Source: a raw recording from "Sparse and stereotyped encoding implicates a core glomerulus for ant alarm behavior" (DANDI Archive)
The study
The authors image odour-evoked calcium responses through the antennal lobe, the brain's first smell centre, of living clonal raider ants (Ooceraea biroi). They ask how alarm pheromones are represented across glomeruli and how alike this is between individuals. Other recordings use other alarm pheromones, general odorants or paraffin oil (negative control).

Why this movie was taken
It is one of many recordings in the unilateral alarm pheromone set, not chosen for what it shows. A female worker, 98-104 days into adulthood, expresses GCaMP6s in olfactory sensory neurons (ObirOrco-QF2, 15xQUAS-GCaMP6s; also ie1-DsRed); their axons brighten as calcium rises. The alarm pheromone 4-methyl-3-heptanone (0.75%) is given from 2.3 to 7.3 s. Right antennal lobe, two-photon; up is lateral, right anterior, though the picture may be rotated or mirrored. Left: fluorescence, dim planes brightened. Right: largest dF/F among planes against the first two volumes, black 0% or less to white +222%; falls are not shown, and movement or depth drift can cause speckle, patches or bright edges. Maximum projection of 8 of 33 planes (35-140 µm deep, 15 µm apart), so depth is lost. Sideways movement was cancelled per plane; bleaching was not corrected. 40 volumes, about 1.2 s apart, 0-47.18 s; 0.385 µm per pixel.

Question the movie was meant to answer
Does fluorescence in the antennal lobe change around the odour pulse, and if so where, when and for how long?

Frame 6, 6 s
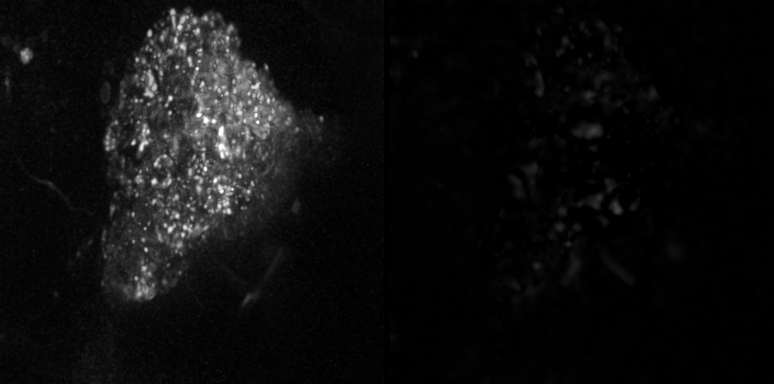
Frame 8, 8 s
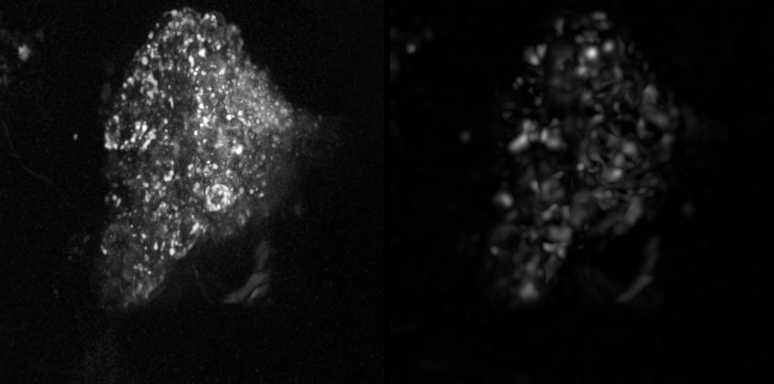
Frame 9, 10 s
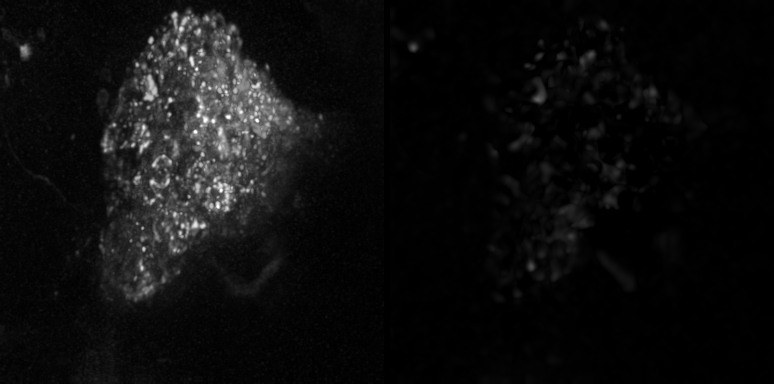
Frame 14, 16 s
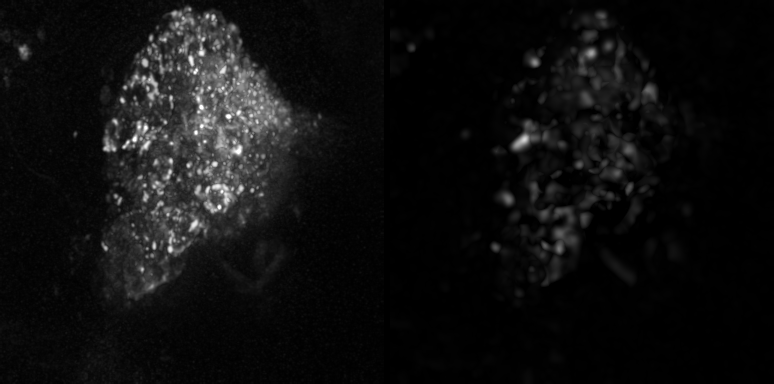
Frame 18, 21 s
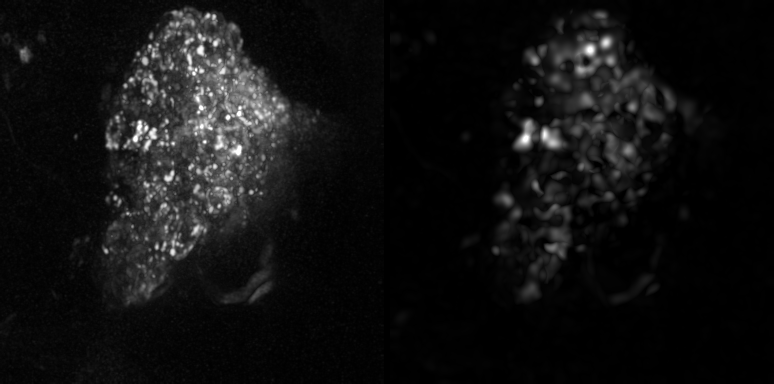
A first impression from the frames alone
Delayed, lasting dF/F at one glomerulus-sized site while the rest of the lobe is quiet. Seen: the patch is faint at 6 s, clear by 10 s, holds its place and shape to 15 s, then drops when the lobe shifts at 16 s. A granular cluster at the same site brightens in the fluorescence. The notes give about 23-33% here while the lobe average is 5-8%. Known: this pheromone is expected to activate few glomeruli, so one isolated site is plausible. Inference: input from one receptor type may begin late in the pulse and outlast it. A bright structure held at a slightly changed depth from 10 to 15 s would look the same, so this is a candidate response only.

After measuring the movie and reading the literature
One ant smell-centre spot probably answers alarm odour
In one ant, a small spot in the smell centre is brighter around and after an alarm-odour pulse than tissue movement seems to explain, and it is bright again in a second trial, though without a no-odour control the odour is only the likely cause.

Two decisive tests cannot be run: no paraffin-oil movie was available, and the movie keeps 8 of 33 planes. What follows is therefore a likely, not a proven, odour response.

The patch is real in the pixels: a granular cluster brightens from 69-73 at 1.2-3.6 s to 106-119 at 9.7-14.5 s. But the lobe jumps in depth, and later the cluster's brightness mostly tracks that. The making of the movie could contribute: the rise map takes the largest change among planes against two baseline volumes that differ in brightness (89 and 73), and a maximum projection can bring a steady structure in from a sparse stack. I used the fluorescence panel and matched volumes by their surroundings, which cancels rigid depth movement but not local distortion.

After matching, 18 of 20 pairs of volumes 1-4 with 9-20 rise more than any of 52 late pairs. With strict matching only one pair remains. A model predicting brightness from the surroundings leaves an excess in 5 of 5 volumes at 9.7-14.5 s (2.5-3.6 SD) and a weaker one at 4.8 and 6.0 s (1.7 and 2.4 SD). The first reader's late onset is thus probably too late. Against this, the 9 volumes at 7.3-8.5 and 15.7-23 s, in the other depth state, show no clear excess. Either the responding part lies outside the planes then, or depth explains more than I think.

A second trial of the same odour in this ant agrees, moderately: all 16 volumes from 4.8 to 23 s lie above prediction, though each by only 1.1-2.8 SD. Its strictly matched pairs (2 of 2) exceed the late maximum; loosely matched ones (0 of 8) do not. One of two other ants given this odour has a rise in a similar place, +17% at 8.5-15.7 s, gone by 33-41 s; it ranks in the top 1.2% of places, not first. That the sites correspond is inferred. The third ant shows none clear. The heptanol trial is not testable.

Best explanation: odour-evoked calcium in axons at one glomerulus-sized site, about 75%; movement about 20%. Cause and mechanism are untested, and duration may reflect lingering odour or the slow sensor.

This would be ordinary. The source's title states sparse, stereotyped coding; the paper could not be opened. The nearest paper opened, PMC11265976, reports 2-4 responding glomeruli to this odour and takes peaks at frames 9-14. Prolonged sensory-axon responses are known in flies (PMC5960692). Only the onset correction and depth check for this trial are new.

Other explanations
1. Depth or non-rigid movement brings a steady bright structure into a plane. For: brightness follows depth after 16 s; excess is absent in the other depth state, including at 7.3-8.5 s; baseline matches are only 0.75-0.87 and volume 1 is already 18-27% brighter than 2-4. Against: surroundings unchanged; size beyond late no-response pairs; similar timing in a repeat. About 20%.
2. Air-flow, mechanical or spontaneous activity. For: no paraffin-oil trial. Against: repeats at a similar time, which air flow would also do. About 5%.
3. Lingering odour or slow GCaMP6s instead of prolonged firing: a rival only to claims about duration; untested.

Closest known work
PMC11265976 (opened) is nearest: same species and GCaMP6s line, same odour, 5 s pulse. Same: sparse responses (median 2-4 glomeruli for 4-methyl-3-heptanone), time courses of six focal glomeruli, peak measured at frames 9-14, nearly the window here. Differs: main ants 2 weeks or 2 months old, 3% or 48% odour, not 0.75%. Left as new: only this trial's onset correction and depth check.
PMC5960692 (opened at passages): fly sensory axons have prolonged responses outlasting a 10 s odour; differs in species, sensor (GCaMP1.3) and odours.
PMC2841603 (not opened; listing only): odour imaging in carpenter-ant antennal lobes.

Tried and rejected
Display dF/F alone: depth steps light the whole lobe (patch 14%, lobe 22% at 8.5 s). A joint depth coordinate across recordings: cross-trial correlation only 0.5-0.6, so trials were matched within themselves. Decay after 16 s in the main movie: volume 15 equals 24-25 at similar depth, so the end is unreadable. rec_16001505 spot at (152, 138): steps up at 2.4 s and never falls; not counted. Heptanol: +13% at 7.3 s against volume 1, but -16% to -3% at 3.6-6.0 s; not counted. rec_16001439 spot was chosen by its rise; among all same-sized places its rank is 0.7-1.2%, not the largest.

